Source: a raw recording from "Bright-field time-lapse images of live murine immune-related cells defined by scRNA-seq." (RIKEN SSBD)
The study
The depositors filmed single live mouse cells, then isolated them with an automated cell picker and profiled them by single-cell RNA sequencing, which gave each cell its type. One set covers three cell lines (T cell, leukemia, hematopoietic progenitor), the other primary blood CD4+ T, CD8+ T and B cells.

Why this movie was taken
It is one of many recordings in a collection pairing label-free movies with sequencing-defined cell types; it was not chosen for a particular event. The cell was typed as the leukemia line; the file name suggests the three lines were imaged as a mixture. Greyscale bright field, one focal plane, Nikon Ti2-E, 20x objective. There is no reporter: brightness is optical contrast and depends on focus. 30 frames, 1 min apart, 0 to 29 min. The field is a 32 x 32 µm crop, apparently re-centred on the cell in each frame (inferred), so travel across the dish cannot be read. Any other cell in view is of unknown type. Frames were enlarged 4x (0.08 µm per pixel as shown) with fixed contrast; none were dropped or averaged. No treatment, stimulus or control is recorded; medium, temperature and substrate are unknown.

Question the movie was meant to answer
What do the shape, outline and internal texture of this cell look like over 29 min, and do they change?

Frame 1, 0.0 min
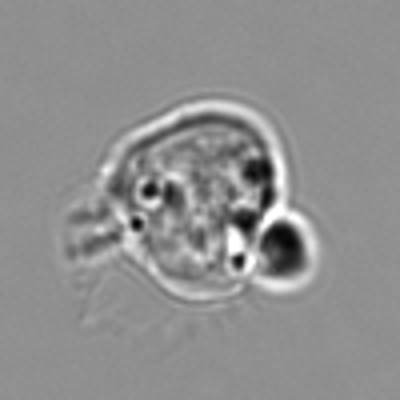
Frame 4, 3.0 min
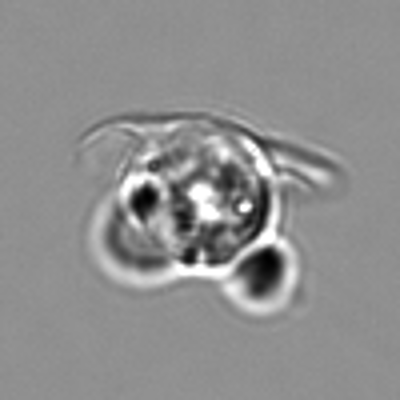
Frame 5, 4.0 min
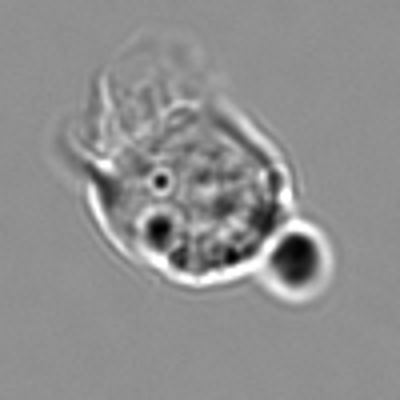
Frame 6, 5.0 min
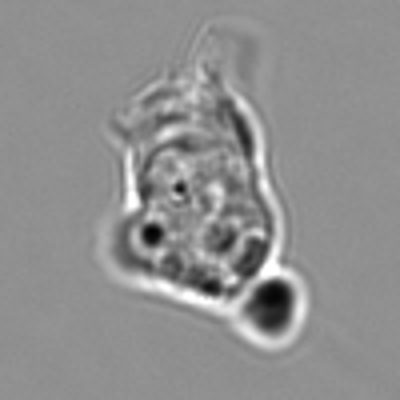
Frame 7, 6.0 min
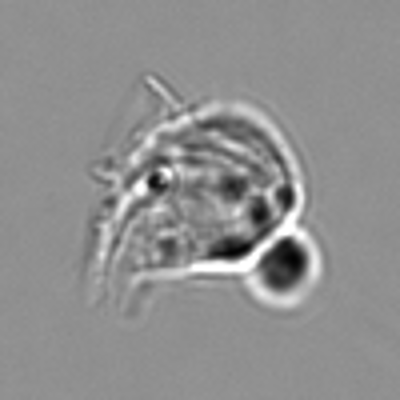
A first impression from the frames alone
The rear, not the front, appears to hold the cell's heading. Seen: sheets, spikes and veils change place almost every minute, yet the knob stays in the same quadrant of the field in all of the first 28 frames. When its streak is visible it mostly points outward in roughly the same direction (about 2, 5, 12-13, 16, 23 and 26 min). The neighbour drifts past toward that same side, as expected if this cell travelled the opposite way. Known: in crawling leukocytes a contractile uropod can stabilise polarity. Inference: direction may be stored in a long-lived tethered rear while actin fronts explore. A cell with no lasting front could then still migrate persistently. The crop is re-centred, so travel is only implied by one neighbour, which may itself have moved.

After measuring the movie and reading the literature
Leukemia cell travels with its knob trailing behind
One mouse leukemia cell crawls about 122 µm in 29 minutes with a dense knob at its back while its thin front sheets keep changing place, but this movie cannot show whether the back stores the direction of travel or is simply towed along.

What cannot be tested comes first. Whether the rear causes the heading needs perturbation, which this record does not offer. The substitute, asking whether the knob's direction predicts the next step, came out negative but would detect a truly rear-led cell only 12% of the time. The memory claim is therefore neither shown nor excluded.

What is seen is one mouse leukemia cell with a dense knob that stays down-right for 28 of 30 frames (R = 0.96) while sheets and spikes change place elsewhere. The crop follows the cell, so travel seemed unreadable. Matching a faint stationary background pattern, with cells masked, recovers it. The cell covers 122 µm net in 29 minutes. Over frames 1-28 it heads directly opposite the knob's mean angle. The neighbour, not used in the matching, stays put to about one pixel while the crop moves 22 µm. So the cell moved and the neighbour did not.

Could processing have made this? Re-centring hides travel but cannot create the lab track; the stationary neighbour checks that. No averaging or dropped frames are recorded. A single weak link (f28-f29) carries the final turn, though other frames support it. One-minute sampling hides the order of events within a step, which limits the memory question.

In 22 of 27 sizeable steps the knob axis matches the step better afterwards than before. Part of that is geometry. A simulated cell with a fixed heading and a passively trailing knob reproduces the steadiness and both alignments, so the knob's constancy needs no memory, although what fixes the heading remains unexplained. In the clearest turn the body moves 16 µm near a spike and the knob swings 64° in the same minute.

Several results go against simple towing. In the only other knob-bearing cell (2 of 2 mostly trail) the cell went about 20 µm back toward its knob, and the towing model fails. The reduced sideways motion of the knob is not significant there (p = 0.26). Protrusions do not predict the next step, and the automatic protrusion axis misses the spike in the clearest turn. A round progenitor drifted 244 µm almost straight, so displacement alone is not crawling in this dataset.

The nearest opened paper, Takesono 2010, already links a stable uropod to the axis of migration in leukemic T cells; rear myosin memory with a freely exploring front is described too. No source paper was found. What remains is a measured case of a familiar, uropod-like trailing knob; its identity is inferred.

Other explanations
1. The rear actively stores heading (the first reader's reading). For: knob axis much steadier than veils and opposite net travel; in plate9_43 the knob kept its side through a reversal and the cell later ran away from it. Against: before-step axis adds nothing over a fixed axis at any horizon; fixed heading plus trailer reproduces the pattern. Test power only 12%, 1 min sampling. About 18%, not excluded.
2. Bulk flow or stage drift moves the cell. For: a round progenitor in plate1_32 moves steadily, 2.6-15.8 µm/min (median 8.4), net 244 of 249 µm path, so non-crawling displacement exists in the dataset. Against: the neighbour is stationary and steps are irregular. About 4% here.
3. External bias such as a gradient fixes the heading. No stimulus recorded; untestable; compatible with the best explanation.
4. The knob is attached debris, a bead or a small dead cell being dragged. For: dense, round, compact. Against: plate9_43 has a granular lobe continuous with its cell; in f16 the knob lies inside the outline. About 20% for knob identity; the trailing result would stand.
5. Registration error. Against: overlaps, restart and neighbour agree. Under 2% for net travel, higher for single weak links.

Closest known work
NEAREST OPENED: PMC2808253 (Takesono 2010; passages read). In leukemic CCRF-CEM human T cells, nocodazole-treated cells that fail to form 'a stable uropod structure which could dictate the axis of migration' turn frequently; ROCK inhibition restores uropods and persistence. Same: stable rear linked to persistence. Differs: human T line, drug-treated.
PMC7877599 (van Haastert 2021; passages read): long-term memory (about 2 min) from rear myosin that suppresses rear pseudopods, with no preferred place within the front sector, plus short pseudopod memory. Same idea; differs: mainly Dictyostelium, and front pseudopods write the axis.
PMC8595366 (Hadjitheodorou 2021; passages read): rear myosin II limits reorientation of HL60 cells. Differs: optogenetics in channels.
Prentice-Mott 2016 PNAS, 'Directional memory arises from long-lived cytoskeletal asymmetries': seen only as cited in PMC8595366, not opened.
PMC3808352: abstract only.
LEFT AS NEW: only the measured track of this label-free mouse leukemia cell, and an ambiguous reversal in plate9_43.

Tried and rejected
First least-squares registration gave false jumps; summing raw z-scores failed before f15; both were replaced by a likelihood penalising uncorrelated overlap. The first protrusion axis was biased toward the knob halo, replaced in a check, still imperfect. By-eye veil angles were made after seeing the track, so their after-step p = 0.019 is not relied on. The 8 min lateral correlation (rho -0.45, p = 0.03) uses overlapping windows and is uncorrected. I first treated the order test as evidence against rear control; its 12% power made me withdraw that.

